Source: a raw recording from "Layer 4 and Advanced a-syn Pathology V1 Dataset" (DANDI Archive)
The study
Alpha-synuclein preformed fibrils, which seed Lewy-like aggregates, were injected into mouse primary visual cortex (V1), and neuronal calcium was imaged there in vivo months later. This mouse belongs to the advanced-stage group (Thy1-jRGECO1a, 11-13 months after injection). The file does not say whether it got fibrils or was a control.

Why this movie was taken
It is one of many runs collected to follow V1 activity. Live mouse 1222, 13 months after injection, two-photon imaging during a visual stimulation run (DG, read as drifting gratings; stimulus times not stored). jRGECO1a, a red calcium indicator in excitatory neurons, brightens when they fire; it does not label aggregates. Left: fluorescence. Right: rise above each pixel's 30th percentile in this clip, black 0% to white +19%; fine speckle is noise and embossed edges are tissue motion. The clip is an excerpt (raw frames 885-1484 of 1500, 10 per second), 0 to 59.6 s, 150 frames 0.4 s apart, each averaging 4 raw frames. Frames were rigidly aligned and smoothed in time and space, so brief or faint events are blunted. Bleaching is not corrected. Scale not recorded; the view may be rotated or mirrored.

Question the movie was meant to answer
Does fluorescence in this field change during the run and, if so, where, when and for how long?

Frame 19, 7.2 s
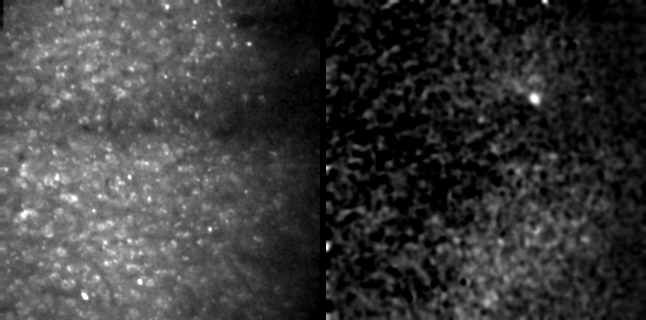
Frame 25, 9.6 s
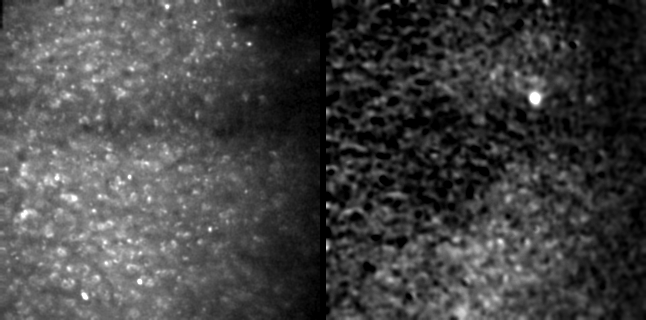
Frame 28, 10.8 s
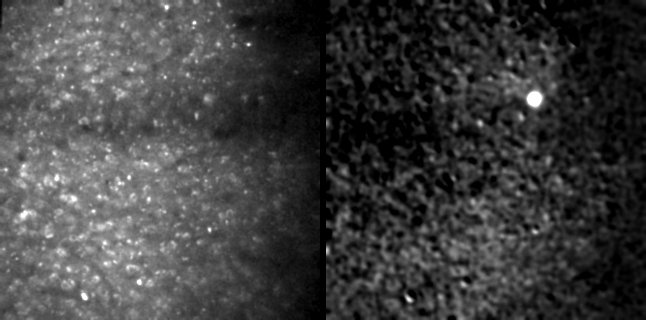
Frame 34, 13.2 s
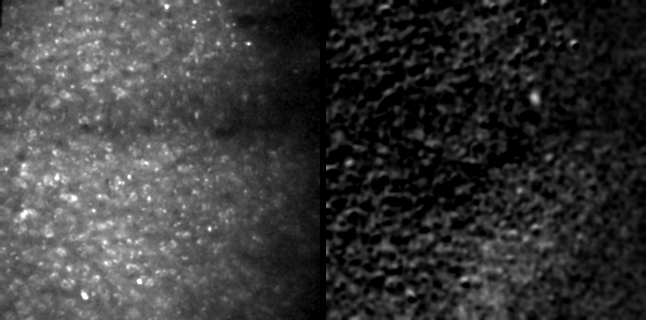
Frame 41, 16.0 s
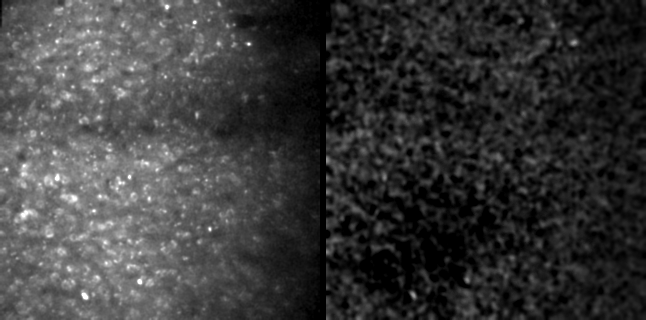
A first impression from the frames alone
One neuron stays bright for about eight seconds in two bouts while its neighbours remain silent. Seen: the soma is absent from the change map at 4.8 s, weak at 6.8 s, clipped at 8.4-11.6 s, a remnant at 13.6 s and gone by 15.2 s. The notes' raw measurements give about 70% at 8.4-8.8 s, a dip to 55% at 9.6 s, about 100% at 11.2 s, then a fall by half in about a second. Established: the published jRGECO1a half-decay after visual responses is 0.1-0.4 s, so a single burst cannot hold the signal this long. Inference: the cell probably fired repeatedly in two close bouts. The cause could be tuned drive lasting through a stimulus, an intrinsic burst train, release from inhibition, or abnormal excitability of an aged or fibril-exposed cell. It does not recur in the next 45 s, which fits poorly with a reliable response to a frequently repeated stimulus.

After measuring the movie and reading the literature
One neuron fires for several seconds, then stops
One nerve cell in the visual cortex of an old mouse brightened in two overlapping bouts lasting about six to seven seconds and then stayed quiet, and an earlier recording of the same mouse holds 13 similar multi-peaked long events.

What cannot be tested comes first: no stimulus times, behaviour, injection status or spike recording exist here, and only 600 of 1500 raw frames were available. The cause of this event is therefore untested.

What is seen is one event in one neuron. It climbs from about 6.4 s to +81% at 8.8 s, sags to +65% at 9.6 s, reaches +110% at 11.2 s and fades by 14-15 s, with no return in the next 45 s. It is 4.5 s wide at half height and 7.4 s at a tenth, so the first reader's two bouts are right and the eight seconds generous.

The brain moved slightly more than usual during the event, and image match was poorest at onset and at the dip. That could have faked two bouts. It did not: of 137 fixed spots, none lost a quarter of its contrast at the dip, while this cell fell to about 0.6-0.65 of the expected level. Averaging and smoothing blur an event by about a second and cannot make one of six seconds. The excerpt hides whether the cell fired at other times, and cuts off a second active neuron at the end.

'Neighbours remain silent' is too strong. No other nearby body shows a large sustained rise, but one spot 55 px away rises 13-15% at 9.2 s, and the surrounding tissue by 2-3%.

Repeated firing is the best reading. Published half-decays of 110-390 ms leave one brief burst far too short, and a second rise needs new calcium entry. Against simplicity, decay here is slower, 0.8-1.1 s, than those values predict after averaging; a tapering spike train or slow clearance must add to it. About a fifth of this mouse's largest earlier events decayed as slowly.

It is not exceptional. In the same mouse two months earlier, 21 of 343 events were complete and lasted at least 5 s, and 13 of those had separate peaks; 12 of 171 lasted as long in another mouse, with bleaching as a caveat. Three of five other movies had none, including the only spontaneous run, but one clip per condition cannot separate stimulus from mouse or field.

A grating response, arousal or movement, and spontaneous bursting remain open. Seconds-long single-cell responses to 4 s gratings are known for this indicator (PMC4846379). Disease is the weakest reading: fibril status is unknown, this field is quiet rather than hyperactive, and the closest seeding study found unaltered kinetics (PMC8643497). No source paper was found. Nothing new remains beyond this single, real, ordinary event.

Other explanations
Probabilities are judgement, not measured. Causes within the main reading:
1. Grating response (about 35%). For: stimulus run; 4 s gratings are used in published work. Against: no repeat in 45 s; schedule here unknown, so weak either way.
2. Movement or arousal (about 30%). For: brain shift, and a small diffuse rise, at 7-13 s. Against: other disturbed moments (24, 29, 47, 54 s) lack the cell; no behaviour record.
3. Spontaneous burst train or reduced inhibition (about 25%). For: sparse, unrepeated. Against: the one spontaneous run had 0 of 22 long events, but it is another mouse. Not testable here.
4. Age- or fibril-related hyperexcitability (about 5%). For: study design. Against: injection status unknown, one event, only 2 cells active in this field and 0 in rec_16238611.
Outside the main reading:
5. Slow clearance or buffering dominating (about 5%). For: slow decay. Against: the second rise needs new calcium entry; seeded cortex showed unaltered kinetics in PMC8643497.
6. Focus, motion or scan artefact (about 2%). For: disturbance coincides with the event, onset and dip. Against: 0 of 137 fixed spots lose 25% contrast at the dip; near puncta change 2-4%.

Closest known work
Nearest: PMC4846379 (opened at passages): jRGECO1a in V1, 4 s drifting gratings, transients tracking the stimulus in single cells, half-decay 390 ms. Same: indicator, area, stimulus class, single-cell responses over seconds. Differs: AAV, anaesthetised, no fibrils, stimulus times known.
PMC6181368 (opened at passages): Thy1-jRGECO1a, V1, gratings. Same: promoter and indicator. Differs: 2-8 months old, lightly anaesthetised, no fibrils, half-decay 110-180 ms (faster than here).
PMC8643497 (opened at passages): cortical calcium imaging 9 months after striatal seeding; larger transients, unaltered kinetics, hyperactivation discussed. Differs: different seeding site and no gratings.
PMC11785254 (opened at passages): hyperexcitability after fibrils in sensorimotor cortex. Differs: area, earlier stage, spiking recordings.
What is left as new: only this individual event; no claim about disease or stimulus.

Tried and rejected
Focus or motion as cause of rise or dip: rejected. Duplicated frames, saturation at this cell: rejected. Following the cell in other recordings: reference images did not register (peak correlation under 0.09). Recovering a stimulus clock: weak global autocorrelation near 4 s appears also in the spontaneous run, so unusable. Fibril versus control: status not stated. Step changes at about 10 s in rec_16238611 and bleaching in rec_16238556 were not taken as neuronal. My first draft said 22 of 343 and 25 of 171 long events; those included events cut by the clip ends, and complete events are 21 and 12.

